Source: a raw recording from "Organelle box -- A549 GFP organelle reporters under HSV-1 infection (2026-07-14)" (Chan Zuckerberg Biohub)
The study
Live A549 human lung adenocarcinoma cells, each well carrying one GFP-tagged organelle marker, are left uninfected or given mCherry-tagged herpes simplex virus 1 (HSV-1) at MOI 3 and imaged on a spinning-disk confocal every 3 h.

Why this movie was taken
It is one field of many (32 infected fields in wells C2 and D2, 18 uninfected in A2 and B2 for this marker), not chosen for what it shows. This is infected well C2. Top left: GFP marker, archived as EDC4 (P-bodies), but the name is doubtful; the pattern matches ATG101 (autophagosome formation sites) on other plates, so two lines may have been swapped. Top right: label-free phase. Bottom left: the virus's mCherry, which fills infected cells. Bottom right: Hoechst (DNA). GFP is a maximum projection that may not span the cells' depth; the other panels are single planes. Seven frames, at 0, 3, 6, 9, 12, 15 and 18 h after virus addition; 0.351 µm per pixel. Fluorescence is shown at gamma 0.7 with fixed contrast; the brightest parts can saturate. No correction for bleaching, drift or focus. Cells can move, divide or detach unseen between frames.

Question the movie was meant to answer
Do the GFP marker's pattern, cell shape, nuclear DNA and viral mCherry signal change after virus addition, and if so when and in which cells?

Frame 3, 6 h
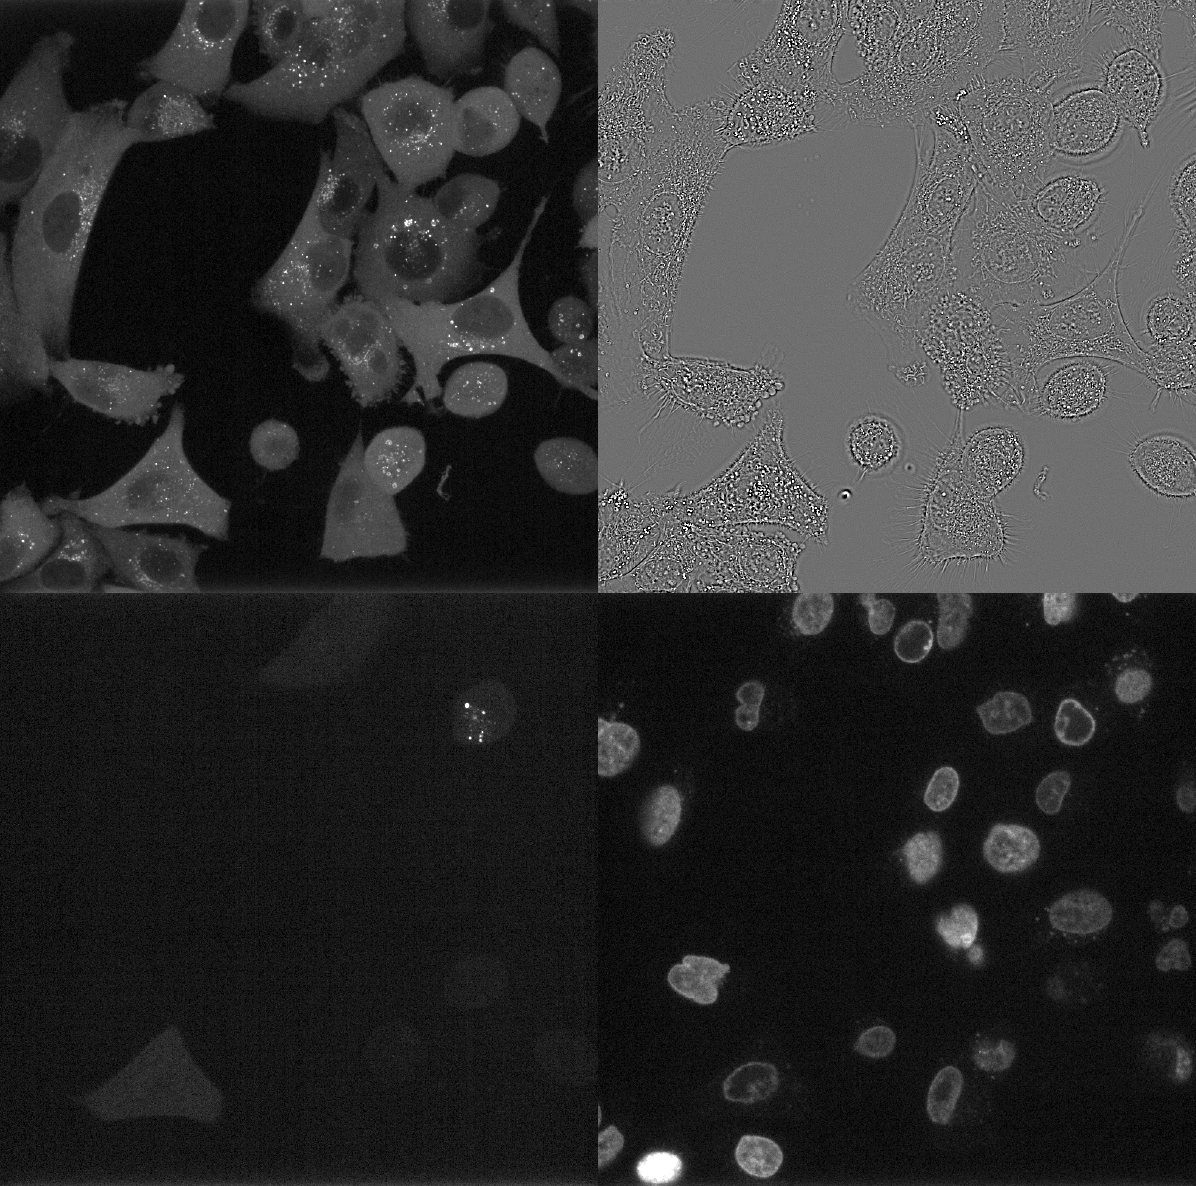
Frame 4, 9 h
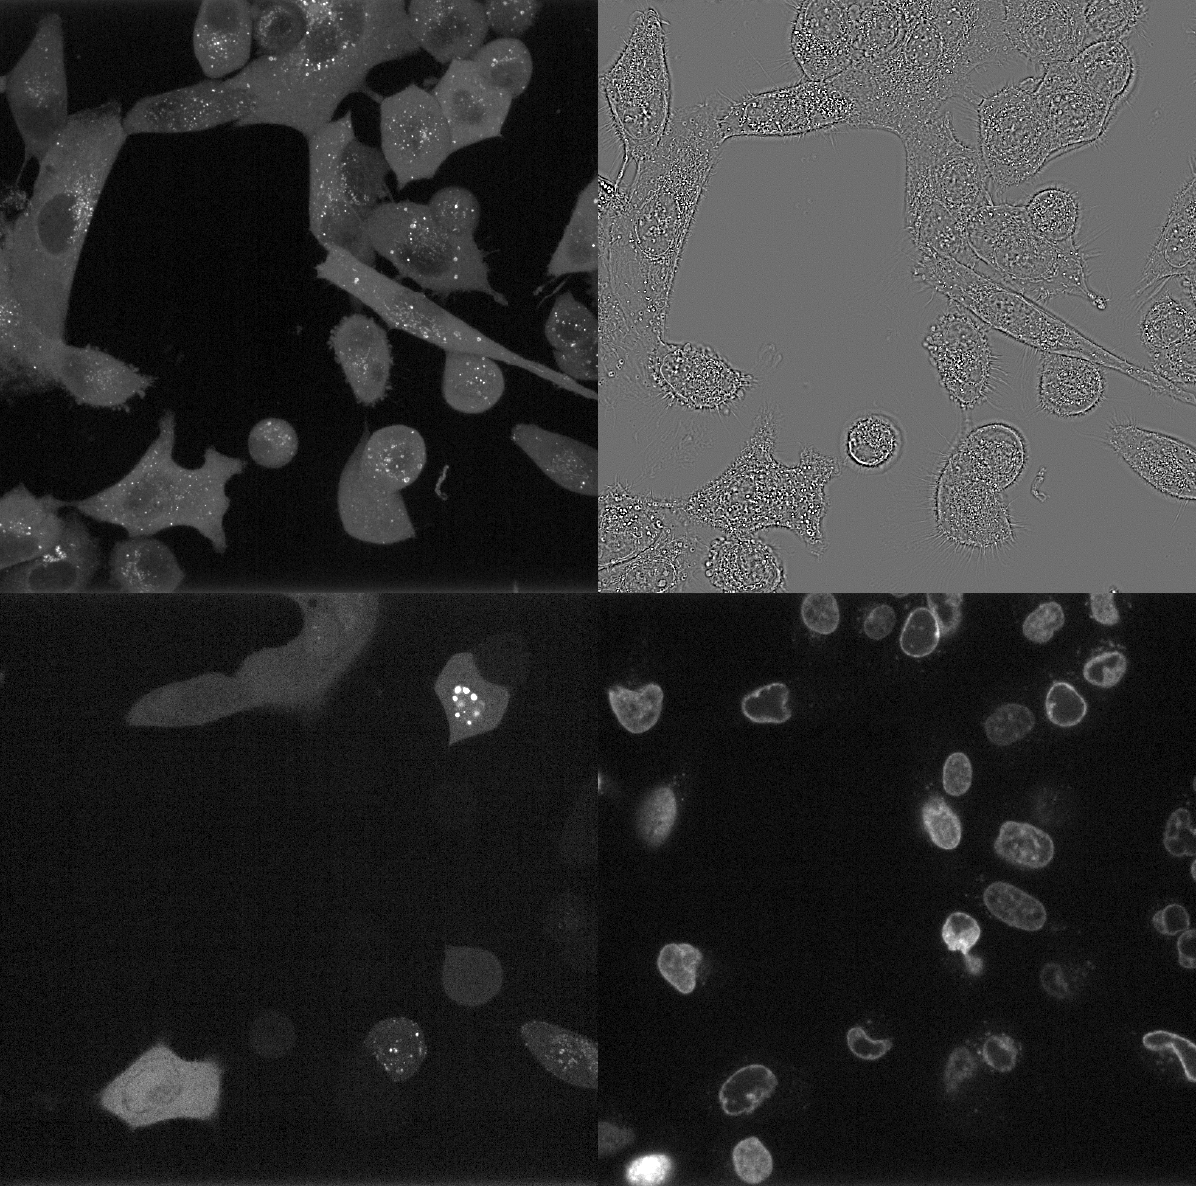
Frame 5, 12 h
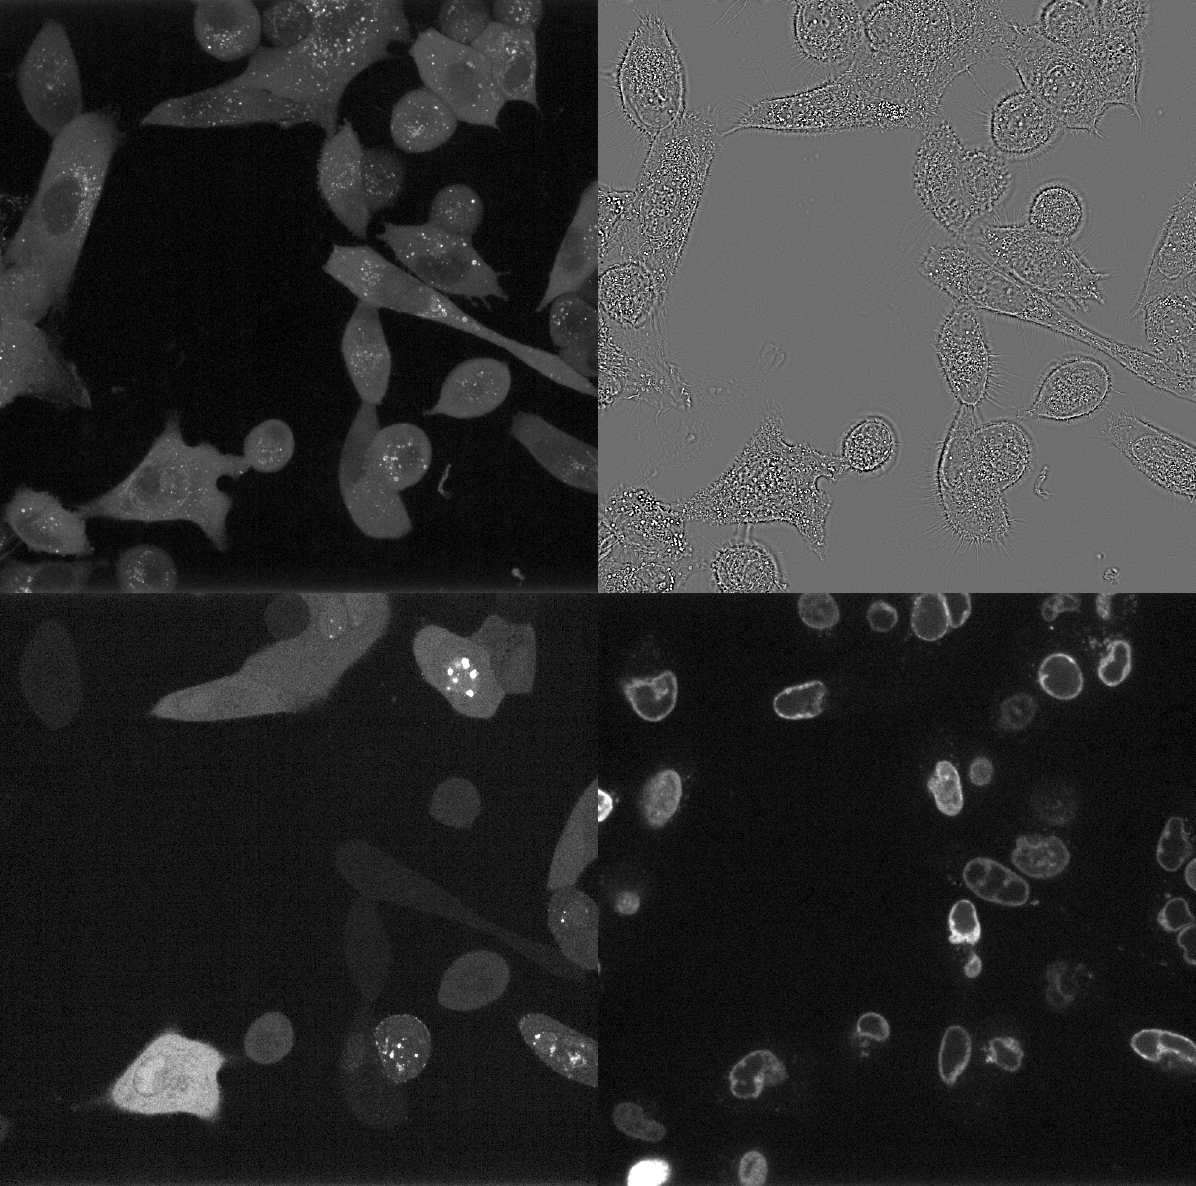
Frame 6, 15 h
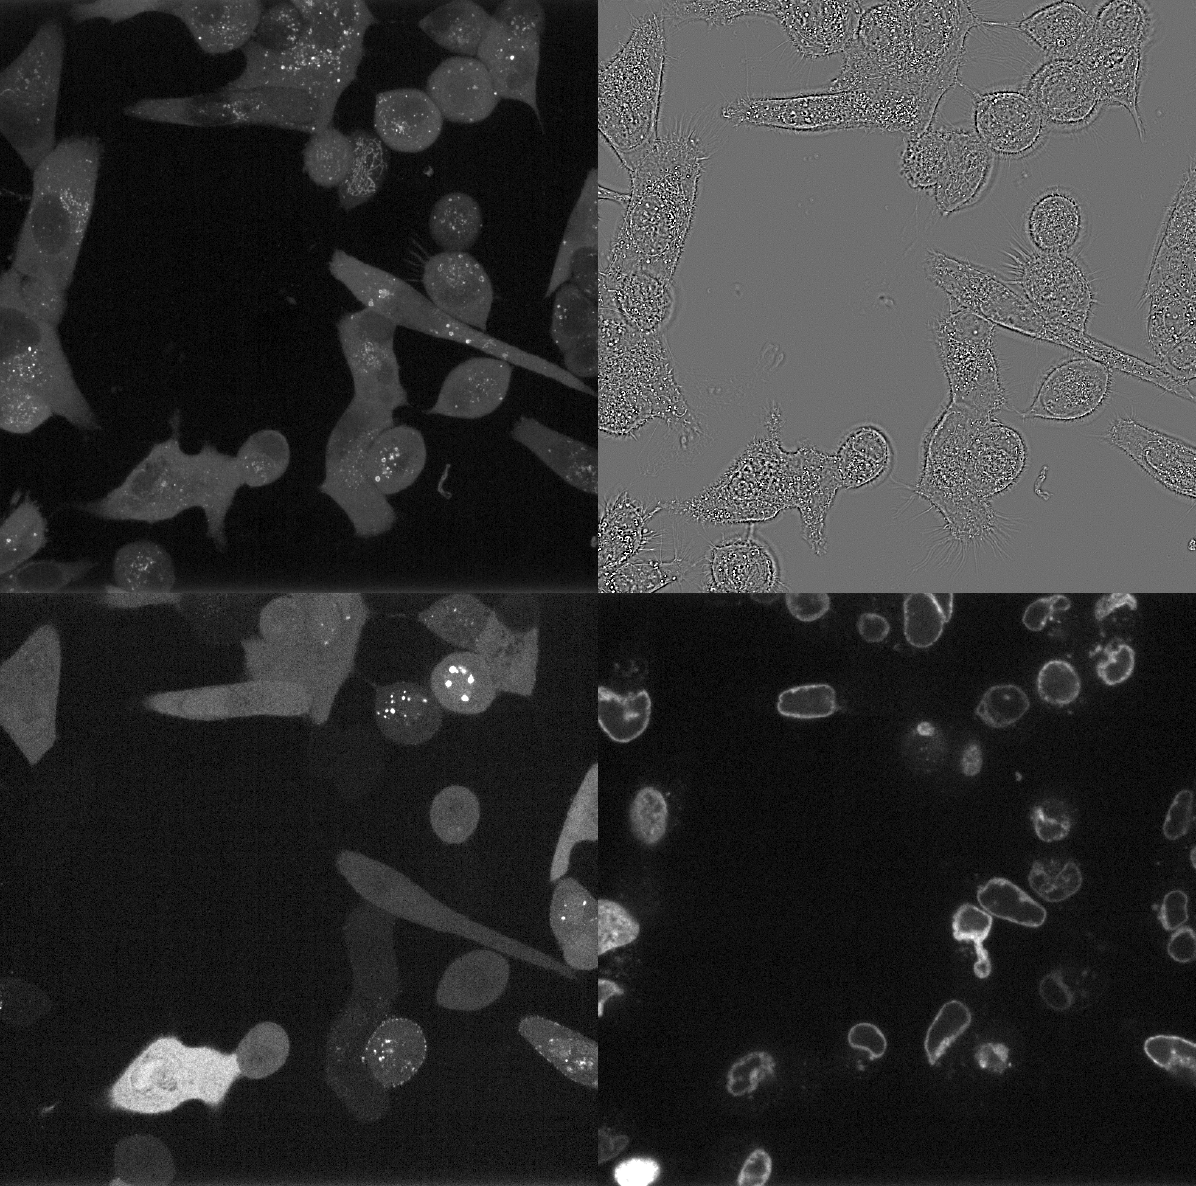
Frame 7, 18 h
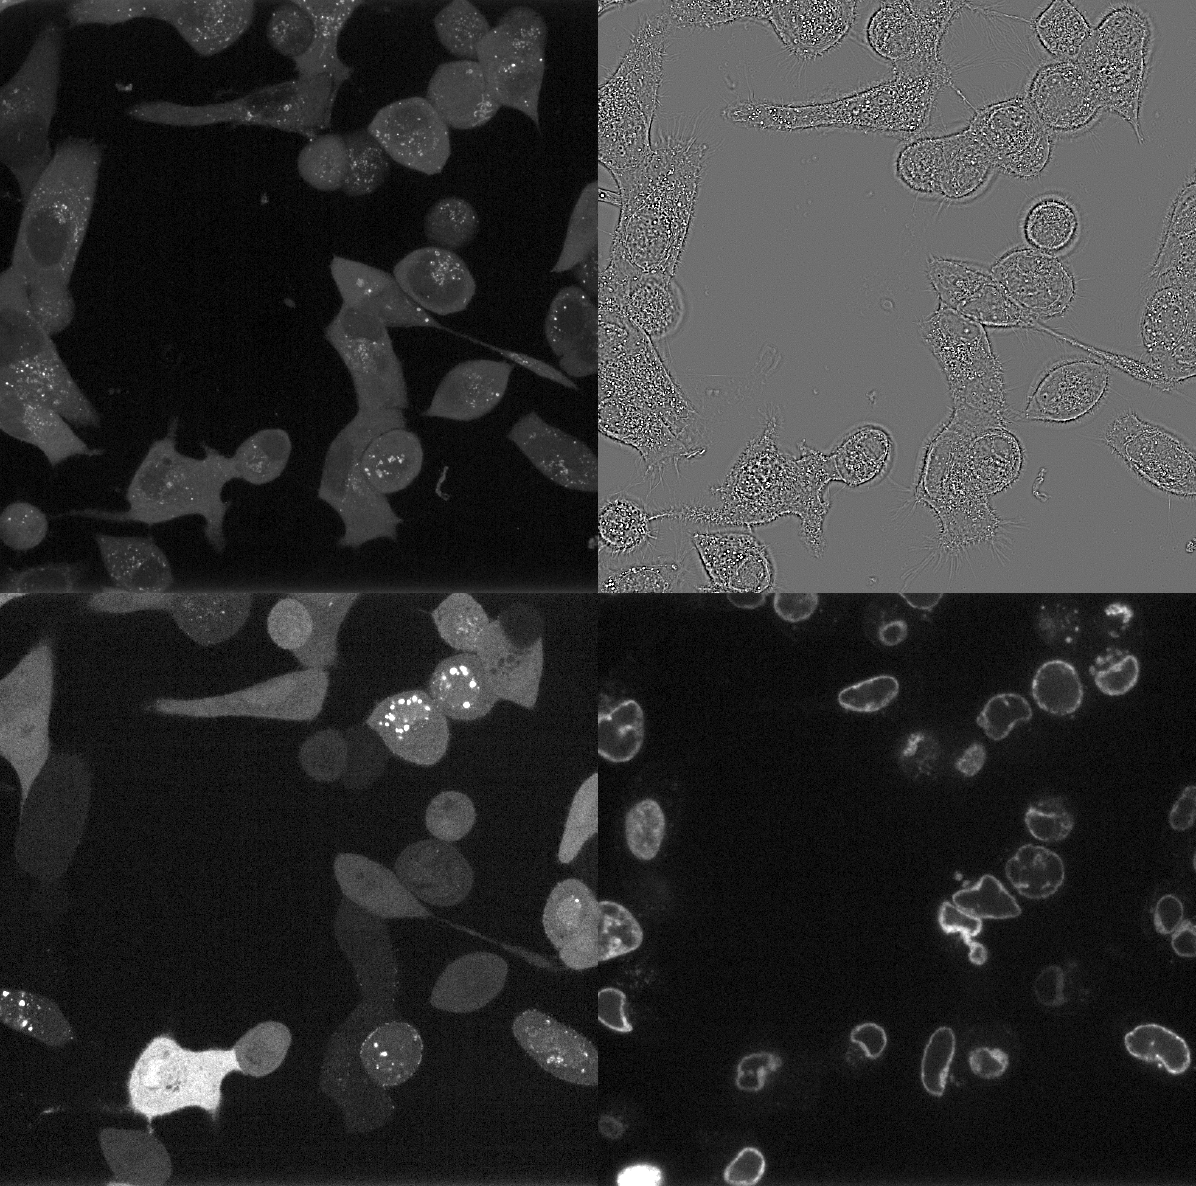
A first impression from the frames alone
Fine mCherry beads line the margin of only two infected cells for at least 9 h. From 9 h to 18 h fine mCherry spots outline the edge of these two cells and are not obvious at the edges of equally or more positive cells. Both cells also carry nuclear puncta, yet the once-rounded cell has large nuclear puncta without an obvious beaded margin. Beading is therefore a separate trait. Inference: if the tag is on a structural protein, the beads may be particles or assemblies held at or under the plasma membrane, either retained after egress or adsorbed from outside. The persistence could mean slow release or continuous turnover, which 3 h sampling cannot separate.

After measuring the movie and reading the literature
Viral beads ring a few herpes-infected cells
Small spots of the herpes virus's red label line the outer edge of one round cell from 12 to 18 h and, for one frame each, three other cells in three fields, which fits the known habit of new virus particles to collect at the cell surface, although what the spots are was not tested.

HSV-1 progeny are built in the nucleus, wrapped in the cytoplasm and delivered to the plasma membrane. A tagged structural protein should give spots inside the cell and later at its rim. The first reader saw rim beads on just two cells from 9 to 18 h.

Decisive tests come first: the tagged protein is not named, and no surface stain, z-stack, wash or electron microscopy exists, so bead identity is untested.

With one noise-calibrated rule, 6 of 207 infected cell-frames in four fields are beaded, from four cells. The round cell provides three: at 12, 15 and 18 h it carries 9, 10 and 9 edge spots in 299, 262 and 219 px, roughly ten times the density just beneath. At 9 h the excess is not convincing (p = 0.084), so the ring is shown for 6 h, not 9. The elongated cell passes only at 15 h and fails at 9, 12 and 18 h. One cell each in D_2_13 and C_2_6 passes once; D_2_0 has none. The dim cell touching the round one has sparse edge spots at 18 h. 'Only two cells' therefore fails, while the second of those two is itself weak.

All six beaded cell-frames are among 52 with strong internal puncta; none of the 155 others is beaded. But 46 of the 52 are not beaded, including the once-rounded cell at 15 h. Absence is well supported only in moderately bright cells, where about 86% of injected beads were recovered; shot noise limits brighter ones. About half of the round cell's inner spots at 9-15 h lie outside the nucleus.

I favour progeny particles at the membrane, about 65%. The cell's own signal rises first, and the beads do not follow GFP. Adsorption was tested: at 12 h mCherry-negative cell edges held 1 spot in 8236 px, against 9 in 299 on the round cell. Against this, stray spots rise on glass and cells by 18 h, so late adsorption may contribute. Membrane patches of a tagged protein would look the same. Persistence of single beads cannot be followed at 3 h spacing.

The mCherry panel is one plane, so no projection made the ring; but in a mid-height cut of a rounded cell, particles over the whole surface appear only at the rim, which may be why this cell stands out (inference).

This is expected biology. HSV-1 particles gather at the periphery from 6-7 h (PMC10883806) and stay on the surface for long periods (PMC8704881). What remains is a small, partly confirmed example in A549 cells with an unspecified label.

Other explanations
1) A tagged tegument or envelope protein or capsid-free particles in membrane patches: fits equally, ~18%; tag unknown.
2) Adsorption from medium: tested. At 12 h edges of mCherry-negative cells in the same field had 1 spot in 8236 px, against 9/299 px on the round cell; at 18 h 4/4007 vs 9/219. AGAINST my reading: stray spots do rise late, on empty glass 1 at 12 h, 4 at 15 h, 7 at 18 h (main), and on mCherry-unsegmented cell area 7, 10, 19 (main) and up to 47 in other4 frame 5, so late adsorption, including on the dim neighbour, is possible. ~7% as the main cause. Selective sticking to this cell is not excluded.
3) Cortical endosomes or autophagic vesicles: no GFP match and few spots just beneath; ~7%, no endosome marker.
4) Noise, edge filter or sampling artefact: ~3% for the round cell at 12-18 h; about one third for the elongated cell and for the single-frame cells elsewhere.
Separate trait: 46 of 52 punctate cell-frames without beads, 0 of 155 others with beads: consistent with a subset of punctate cells, but plane, shape, brightness and stage are uncontrolled, so a distinct cell trait is untested.

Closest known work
Nearest: PMC10883806 (opened in passages; Bergeman 2024). HSV-1 with gM-pHluorin and mRFP-VP26: single particles exit by exocytosis and accumulate at the cell periphery and contacts in several cell types, beginning at 6-7 h, cell-type dependent. Same: red virus spots at cell margins. Differs: known capsid tag, fast TIRF, clusters at preferred sites rather than beads spread along a rounded cell's margin; no A549 in the passages read.
PMC8704881 (opened in passages; review): progeny stay tightly bound to the outer surface for a prolonged period; cites >80% attached in Vero cells. Bulk assay, not imaging.
PMC7948757 (opened in passages): gC-mCherry concentrates at the plasma membrane of rounded late-stage fibroblasts; stage varies strongly between cells.
PMC3432071 (opened in passages): fluorescent VP26 can form nuclear aggregates depending on tag and cell type.
PMC4256261, PMC4959669, PMC8150390, PMC3838292: abstracts only.
Left as new: only that it is visible in a few A549 cells with this label.

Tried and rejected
Contour profile with running-median detrend missed closely spaced beads (1 at 12 h). A 5-MAD cut was inflated by the cells' own puncta and gave weaker p (0.034, 0.0033, 0.00043 at 12-18 h). A fixed cut passed shot noise in bright cells. A cut calibrated on 141 smooth cell-frames replaced them; thresholds were chosen after seeing the cells, so p values are descriptive. GFP bleed-through and adsorption as first cause were tested and not supported. DATA HANDLING: mCherry is a single plane, so a maximum projection cannot have made the ring; but a plane through a rounded cell shows surface particles only at its rim, so beads spread over the whole surface would look like a ring, and beads in other planes are missed. Gamma was inverted before measuring; fixed contrast and size reduction do not create a ring in one cell only. GFP is a projection, so its lack of match is weak evidence. Excerpting: one of 32 infected fields, 4 checked.

